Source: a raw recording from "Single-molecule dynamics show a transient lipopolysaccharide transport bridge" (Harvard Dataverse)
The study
The authors label one subunit at a time (LptA, B, C, D or E) of the machine that carries LPS from the inner to the outer membrane, and film single molecules in bacteria, inferred to be live Escherichia coli. Short-interval movies (0.1 s per frame) serve tracking; slower ones (0.5-1.3 s) serve spot lifetimes.

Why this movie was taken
It is one of several lifetime recordings of labelled LptC, the inner-membrane-anchored subunit, in untreated cells. The collection also includes other subunits, induction of LptC variants and LpxC inhibition, with controls. Grey is LptC fluorescence; tag and exact dye are unknown. TIRF lights only the side of each cell next to the coverslip. Cell outlines are not shown, and no stimulus is recorded. Frames are 0.50 s apart (exposure unknown), 0-74.8 s, the first 150 of 400 frames (200 s). The field is a spot-rich 30.7 µm square crop, enlarged 2x to 0.080 µm per pixel, lightly smoothed, with one static background subtracted and fixed contrast; the brightest objects saturate. There is no bleach or drift correction. Spots are diffraction-limited; they can vanish by bleaching, blinking or leaving the lit zone, and some may be dye on the glass. Brightness and spot counts cannot be compared between movies.

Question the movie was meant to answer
How long do individual LptC spots remain visible, and do they stay in place or move while visible?

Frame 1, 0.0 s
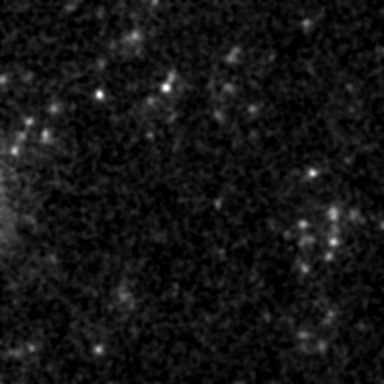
Gram-negative bacteria such as *E. coli* armour their surface with LPS, which is made at the inner membrane and must cross the watery periplasm. In established models, LptB2FG uses ATP to pull LPS from the inner membrane and pass it to LptC. LptC is held by one transmembrane helix, and its periplasmic domain hands LPS on to LptA. LptA bridges to LptD-LptE, which inserts LPS into the outer membrane. A complete bridge would tie LptC to a nearly immobile outer-membrane partner, whereas unbridged LptC should diffuse within the inner membrane. Following labelled LptC therefore probes how long it stays confined, though bleaching also limits how long a spot lasts.

At this moment LptC appears as sparse, separate puncta, as expected if few labelled copies are visible per cell. Several spots gather in groups a few micrometres across, including two roughly parallel rows in the close-up, probably LptC in one or more neighbouring cells, although no outlines confirm this. The brightest puncta may hold several labelled molecules, and the elongated ones may be unresolved neighbours or LptC that moved during the exposure. Isolated spots could be dye on the glass. One frame cannot distinguish anchored from mobile LptC, or show whether any bridge is complete.

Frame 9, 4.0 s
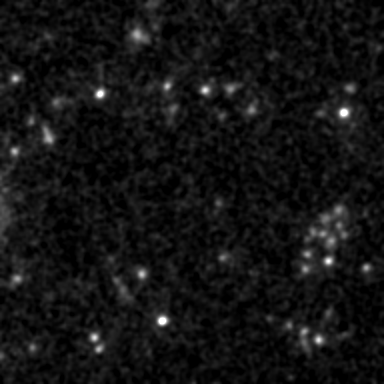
LptC is already showing two behaviours. In the dense group near the right side, two puncta at its lower end stay within a few tenths of a micrometre for the whole 4 s, while the pattern above them reshuffles between frames and the two rows seen at first dissolve, so those rows were not a fixed arrangement. Unbridged LptC diffusing in the inner membrane could cross that distance between frames, so the changing spots are probably mobile, though blinking would look similar when neighbours are this close. The steady pair fits LptC held by a bridge, but confinement alone does not prove one.

Outside that group, one isolated punctum remains fixed throughout. Another appears at 2.0 s, brightens by 2.5 s and then holds its place, while a third is lost by 1.5 s. Such onsets could be fluorophore recovery, LptC entering the lit zone or slowing, or dye landing on glass; the loss could be bleaching, blinking or departure. Neither marks LptC binding or release by itself.

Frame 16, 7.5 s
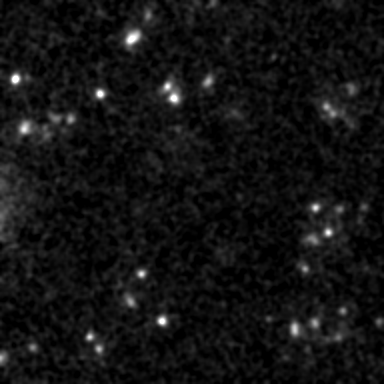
LptC keeps splitting into a confined set and a restless set, and the confined spots are now ending at different times. In the dense group, one of the two steady lower puncta disappears between 6.5 and 7.0 s, while its partner still marks the same site at much the same brightness as at the start. At the group's other end a punctum appears by 6.0 s and stays put through 7.5 s, amid neighbours that keep rearranging. This fits LptC being held at scattered sites, probably by bridge partners, while unheld copies diffuse around them.

Elsewhere, a bright, fixed punctum is lost between 7.0 and 7.5 s, leaving dimmer spots nearby. Bleaching or escape from a tether followed by fast diffusion could explain this; the nearby spots cannot be identified as the same molecule. By contrast, another punctum flares at 4.5 s and is gone by 6.0 s, whereas several isolated ones never move. Such immobility suits tethered LptC, but equally dye on glass.

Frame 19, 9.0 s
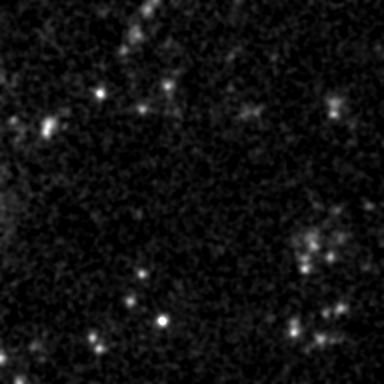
LptC spots are now ending in ways that hint at different causes. The isolated punctum near the left edge, which had brightened at 6.5 s, drops back between 7.5 and 8.0 s to roughly its earlier level, persists in place at 8.5 s, and is gone by 9.0 s. Stepwise changes without movement look more like bleaching or blinking of two or more fluorophores than LptC breaking free, though it could be dye on glass. In the upper pair, one member, present only since 7.0 s, fades and spreads at 8.0 s and is nearly lost by 8.5 s while its partner stays; a mobile copy passing through fits so brief a stay better than release from a long-lived bridge.

In the dense group, the confined punctum at the far end dims at 8.0 s and is gone by 8.5 s, after about 2 s. The lower one has kept its site for all 9 s, changing little in brightness. Probably some LptC is tethered much longer than other copies, but bleaching and blinking also shape these times.

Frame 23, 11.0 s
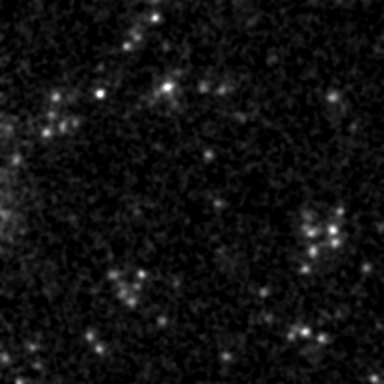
Confined LptC and mobile LptC now appear to share the same small patches. An elongated punctum toward the left at 9.0 s resolves into one spot that keeps its site through 11.0 s and others that scatter around it. In the dense group the long-lived lower punctum has lasted 11 s, and a neighbour holds nearly the same place from 10.0 to 11.0 s while the copies above rearrange every frame. This fits LptC diffusing in the inner membrane and being held, probably by bridge partners, at scattered sites, although crowded spots cannot be linked reliably at this interval.

Spot lifetime is not the same as binding time. One member of the fixed lower-left pair nearly disappears at 9.5 s and returns to the same site by 10.0 s, which favours blinking over release and rebinding. Nearby, the brightest isolated punctum drops sharply between 10.5 and 11.0 s without moving, as expected from bleaching or blinking, perhaps partway through that exposure. No rearranging LptC has been seen around it, so dye on glass is as likely a source as LptC.

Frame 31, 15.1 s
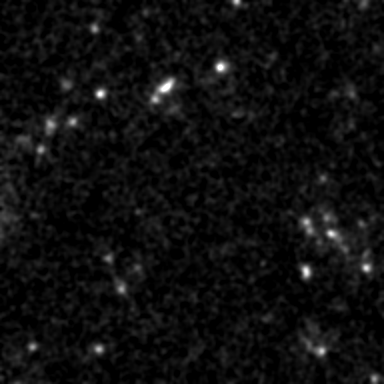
LptC can be held far longer than the crowd around it stays visible. In the lower-left-centre group several copies are present at 11.0 s, but by 12.6 s only one punctum stands out. It has marked the same site since 3.5 s, stays through 14.6 s and is gone by 15.1 s, when others appear nearby. This fits one LptC held for about 11 s, probably by a bridge, while unheld copies diffuse or briefly go dark, although a chain of replacements at one site would look alike.

In the dense group, the long-lived lower punctum has now lasted 15 s. At 15.1 s it is brighter and elongated, probably because a second LptC arrived; its higher neighbour ended by 12.6 s. Higher in the group, another copy keeps one place from 12.0 to 15.1 s.

Blinking still complicates lifetimes: an isolated punctum beside the dense group fades at 11.5 s, dims again at 13.1 s and returns each time to the same site. The brightest isolated punctum near the bottom, already falling at 11.0 s, is gone by 11.5 s. One member of the lower-left pair is lost by 12.6 s without returning, so bleaching or release are both possible. A bright punctum near the top appears by 14.6 s and stays put, but dye landing on glass would look the same.

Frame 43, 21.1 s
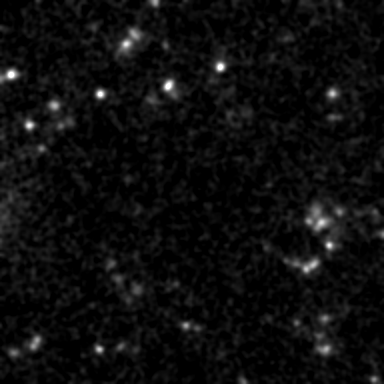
LptC at the dense group now shows what may be a capture. The copy that had kept one place since 12.0 s shifts step by step after 15.1 s, covering about 1 µm in 1.5 s, and from 17.1 s a sharp punctum at the end of that path holds one site through 21.1 s, at least 4 s, while its neighbours reshuffle. That fits LptC leaving one place, diffusing along the inner membrane and becoming held again, probably by a bridge, although the copies cannot be linked with certainty.

The lower punctum has kept its site for 21 s. It is single again at 16.1 s, supporting a brief second LptC at 15.1 s rather than a shift. The arc through it at 21.1 s may be several copies passing, or motion blur.

Beyond the group's right side, another punctum fades, goes dark from 16.6 to 17.6 s, returns to the same site and is gone by 20.6 s, favouring blinking over release and recapture. Near the bottom, a bright punctum appears by 17.1 s, stays fixed through 20.1 s and is nearly gone at 20.6 s. No mobile LptC has been seen around it, so dye on glass is likelier than a tethered copy.

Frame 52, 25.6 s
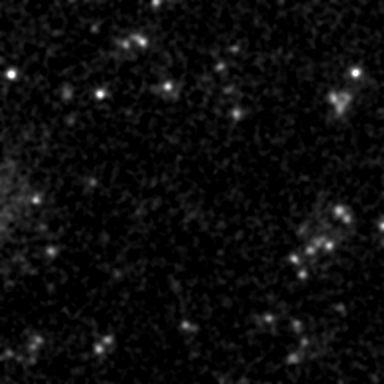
LptC dwells in the dense group now turn over. The probable capture has strengthened: the sharp punctum seen since 17.1 s keeps its site through 25.6 s, about 8.5 s, while copies around it rearrange. At the upper end another stays within a few tenths of a micrometre from 21.1 s, as LptC held or loosely confined would. The long-lived lower punctum is last seen at 21.6 s, after nearly 22 s, with a second copy about 0.6 µm away; only that neighbour is visible at 22.1 s, and it fades by 23.1 s. Bleaching or release could have ended the long dwell. Two puncta nearby at 25.1-25.6 s are offset by about half a micrometre or more, so they are probably other copies.

Above mid-field, a bright fixed punctum drops to a faint remnant between 22.1 and 22.6 s as another spot appears about 1 µm away and stays for about a second. From 24.1 s signal lies progressively closer to the first site, and a dimmer punctum is back there by 25.6 s. LptC slipping free, diffusing and being caught again at the same site would fit, but so would partial bleaching with a mobile neighbour passing.

Two isolated puncta stay bright and motionless throughout, still indistinguishable from dye on glass.

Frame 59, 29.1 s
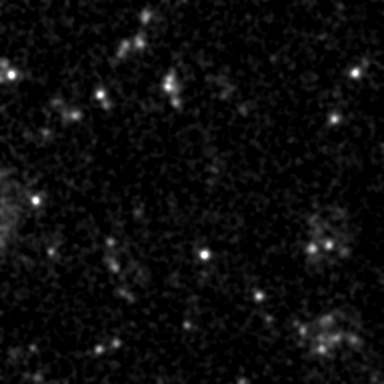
LptC in the dense group now shows how unequal its dwells are. The probable capture seen since 17.1 s has held one site for 12 s, the expected behaviour of a tethered copy, while a neighbour about 1.4 µm away repeatedly dims and brightens near one place, through blinking or successive visitors. The upper-end copy dims at 26.1 s, is back near the same place through 27.1 s, then gives way to one about half a micrometre off that fades by 29.1 s, so its hold was looser or shorter. The lowest copies scatter and are gone by 28.1 s.

In the upper-right group, a crowded patch gives way to one punctum that stays within about half a micrometre from 28.1 to 29.1 s. That may be mobile LptC slowing into a tether, but it is brief.

Sudden appearance remains ambiguous. In mid-field, a lone punctum appears at 26.1 s, saturates by 26.6 s and never moves; with no mobile copies around it, dye on glass is at least as plausible as LptC. Left of it, another appears at 26.6 s and fades in place. The mobile LptC seen below it keeps to a rod-shaped band, presumably one cell, whose end lies about 1 µm away, so this punctum may lie just outside that cell.

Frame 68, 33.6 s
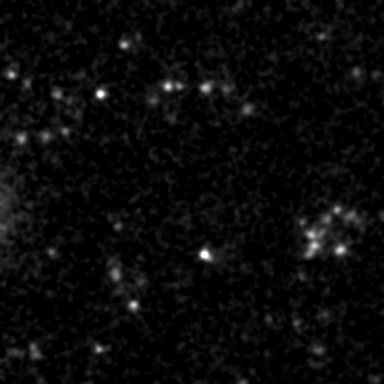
One of the longest dwells in the dense group now ends, perhaps by release. The LptC I called a probable capture keeps its site through 32.6 s, more than 15 s since 17.1 s, but the site is empty by 33.1 s. A dim punctum then lies about 0.8 µm away and is brighter nearby at 33.6 s. An LptC freed from its bridge could diffuse that far in the inner membrane, but bleaching of the first copy and arrival of another would look the same. Its neighbour wanders by a few tenths of a micrometre and splits in two at times, favouring successive or loosely confined visitors over one blinking molecule.

Other dwells are shorter. In the lower-right group a punctum brightens at 30.1 s and is gone by 31.1 s while mobile copies rearrange. Left of that group, the isolated punctum ends by 32.1 s, leaving dim signal about half a micrometre away.

Toward the upper left, the bright isolated punctum has a second, dimmer one about 0.9 µm beside it through 32.6 s, gone by 33.6 s. Two emitters therefore sat there together, with no mobile LptC around them. The lone mid-field punctum has not moved but gains a shoulder by 33.1 s, probably another second emitter; neither case rules out dye on glass.

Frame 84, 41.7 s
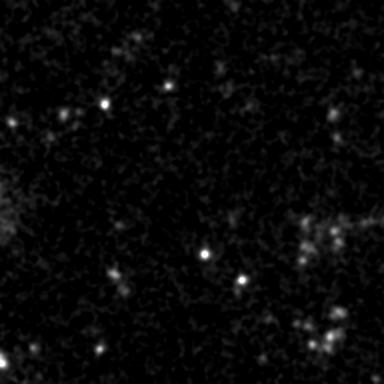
Two bright sites now change over in a way that at first looks like LptC moving between bridges. Toward the upper left, a bright isolated punctum keeps one site through 39.2 s; at 39.7 s a faint remnant is left there and a similar punctum sits about 0.9 µm away, where it stays. Other fixed puncta do not shift, so drift is excluded. Loss and gain within half a second favour one emitter jumping, but the new site is where a second emitter sat beside the first until 32.6 s, so exchange is also possible. No mobile LptC has been seen within about a micrometre of either site, as there is around the crowded groups, so dye on glass is likelier than release from one bridge and capture by another.

At the lower margin of the dense group, a copy holds its site from 34.1 to 39.2 s and is gone by 40.2 s, while those above reshuffle. Near the top, LptC forms a streak nearly 4 µm long at 39.2-40.2 s and disperses by 41.7 s, probably mobile copies spread along one or two rod-shaped cells.

The mid-field punctum loses its shoulder by 36.1 s but stays, so the second emitter was brief. A saturating punctum beyond it, new by 41.7 s, is unexplained.

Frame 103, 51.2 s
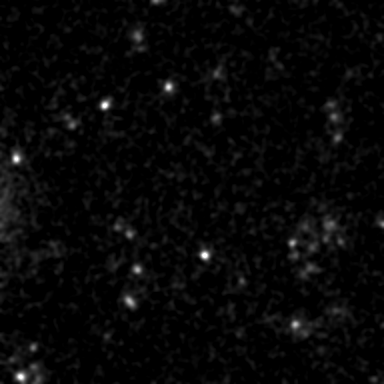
Confined LptC persists amid changing neighbours, and some sites look occupied repeatedly. In the lower-right group, a dim punctum marks nearly the same place throughout these 9.5 s, then brightens by 49.7 s and outlasts the copies around it. That fits LptC held by a bridge, perhaps joined by a second copy, though successive visitors could also produce it. In the lower-left-centre group, two puncta hold separate sites from 48.2 to 51.2 s while nearby LptC rearranges. The dense group mostly reshuffles, without one clear long dwell.

Near the top, a bright punctum keeps its site as others appear beside it at 43.2 and 48.2 s and leave; such company makes LptC in a cell more likely than dye on glass.

The unexplained mid-field punctum drops sharply by 49.7 s, leaving dim signal at its site, so bleaching or blinking is likelier than release. The saturating flash at 46.2 s is confined to one sampled moment and gives no evidence of binding.

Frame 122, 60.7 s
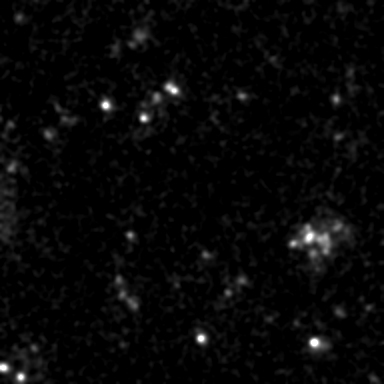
LptC now shows clear long dwells inside the dense group. One copy at the group's edge, there since 50.2 s, keeps its site through 60.7 s while its neighbours crowd in, thin to a few by 56.2-57.7 s and surge again at 60.7 s. At the upper end another holds from 52.2 to 57.7 s, at the place where a copy lingered from 21 to 27 s. Both fit LptC held by bridges among diffusing copies, and the second suggests a site used twice. The surge is probably several copies overlapping in the lit zone or recovering from dark states; it does not show clustering.

Near the top, mobile copies line up beside the persistent punctum. About 3 µm away a dim punctum appears at 52.7 s, brightens at 55.7 s and holds through 60.7 s. Diffusing LptC caught by a bridge and then joined by a second copy would fit, though the copies cannot be linked.

In the lower-right group, the persistent punctum flares at 53.2 s, then falls back to its earlier dim level and still marks its site at 60.7 s. A second copy coming and going explains this better than the end of a dwell. The bright mid-field punctum drops by 52.7 s but persists dimly at its site, favouring partial bleaching over release.

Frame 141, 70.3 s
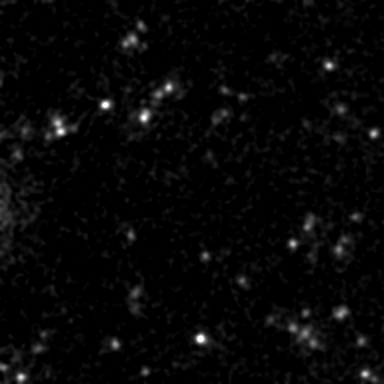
LptC keeps its long dwell at the edge of the dense group: that copy is seen in every frame from 60.7 to 70.3 s, about 20 s since 50.2 s, while its neighbours regroup around it. This fits tethering by a bridge, although replacement by another copy within half a second cannot be excluded. The surge at 60.7 s has thinned by 62.2 s, supporting transient overlap rather than lasting clustering.

From 67.8 to 68.8 s several LptC copies trace an oval roughly 4 µm across, which breaks into separate spots by 70.3 s. Taken together, the positions that mobile LptC has visited in this group so far fall into several rod-shaped bands lying side by side, so the oval is probably a chance arrangement of copies in neighbouring cells and does not show a protein ring.

In the lower-right group, a saturating punctum is gone by 61.2 s and mobile-looking copies fill its surroundings; bleaching or departure could explain the loss. Near the top, persistent puncta hold their sites, whereas LptC farther left reshuffles. The isolated lower-centre punctum, saturating since 59.7 s, is still motionless with no mobile LptC seen around it, so dye on glass is the likelier reading.

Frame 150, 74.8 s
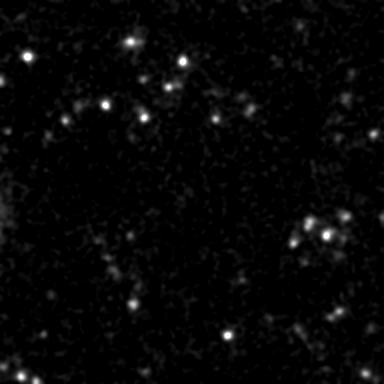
The second apparent change of site again concerns a punctum that is probably not LptC in a cell. The isolated lower-centre punctum keeps its place through 73.3 s; by 73.8 s that site is empty and a similarly bright punctum sits about 2.1 µm away, where it stays. Other fixed puncta do not shift. Loss and gain within half a second suggest one emitter jumping, though exchange of two is possible. No mobile LptC has been seen around either site, so dye hopping on the glass explains it more simply than release from one bridge and capture by another.

In the dense group, where mobile copies do surround the held ones, the edge copy reaches nearly 25 s at its site, apart from a brief brightening at 71.8 s, probably a passing neighbour. A second copy holds close by from 72.8 s, and a third appears by 74.3 s and brightens in place; both fit tethering, though these dwells are short.

Toward the upper left, the isolated punctum dims to under half its brightness at 73.3 s and recovers at the same site, favouring blinking. Visible lifetimes therefore still cannot be read directly as bridge lifetimes.

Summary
In established models, LptB2FG uses ATP to extract LPS from the inner membrane and passes it through LptC, LptA and LptD-LptE to the cell surface. A complete bridge should hold LptC beside a nearly immobile outer-membrane partner, while unbridged LptC diffuses; inner-membrane TolA slows in this way when a colicin links it to outer-membrane proteins [PMC5852019]. The movie fits such a mixture. Over 75 s the mobile LptC traces rod-shaped bands about 3.5-4.5 µm long, presumably cells, and the dense group is several of them side by side. There, copies rearrange between frames from the start, while one lower punctum keeps its site until 21.6 s, another from 17.1 to 32.6 s, and an edge copy from 50.2 s to the end. Most other dwells last only seconds. Copies probably overlapped briefly at 60.7 s and thinned by 62.2 s, so lasting clustering is not supported. Many bright fixed puncta, including the two that jump at 39.2-39.7 s and 73.3-73.8 s, lie away from every band and are probably dye on glass. Several puncta dim or vanish and return in place, indicating blinking. The cells showed no clear overall change in state, as expected without a recorded stimulus.

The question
Partly answered. LptC spots both stay and move. Within cells, confined spots last from about 2 s (6.0-8.0 s) through more than 15 s (17.1-32.6 s) to nearly 22 s (0-21.6 s), and the edge dwell is cut off at nearly 25 s (50.2-74.8 s). Mobile copies change position within 0.5 s (0-4 s, 9.0-11.0 s), too fast to link reliably when crowded. Visible lifetime is not bridge lifetime: blinking interrupts it (9.5-10.0 s), bleaching can end it, and several emitters can prolong it. Spots fixed for 5 s or more are roughly twice as common away from the bands as on them, so lifetimes pooled without cell outlines would be lengthened by probable dye on glass. The movie does not show whether any held LptC is bridged.

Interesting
1. A punctum above mid-field, where two or more bands meet, occupies nearly the same site in every frame from 0 to 74.8 s while mobile neighbours come and go. This could be a long-lived bridge, a site that recruits LptC repeatedly, or dye that happens to lie there. Confidence is high for the site and low for the cause. Co-imaging LptD and counting bleaching steps would test it.

2. Inside the cells, LptC may be released and caught again. In the dense group a copy held from 12.0 to 15.1 s shifts about 1 µm in 1.5 s and is then held from 17.1 s; above mid-field a spot about 1 µm from a held site is followed by return to it (22.6-25.6 s); and one site is used at 21-27 s and again at 52.2-57.7 s. Confidence is low to moderate, because the copies cannot be linked with certainty. Faster imaging, cell outlines and a bridge-defective LptC variant should separate this from emitter exchange.

3. LptC spots keep appearing in the dense group: about nine are detected per frame at first and about seven from 22 s to the end, with no further decline. Visible copies may be replenished by diffusion from unlit membrane or by dark-state recovery. Confidence is high that spots recur, low on the source. Bleaching the lit membrane and comparing recovery in live and fixed cells would test this.

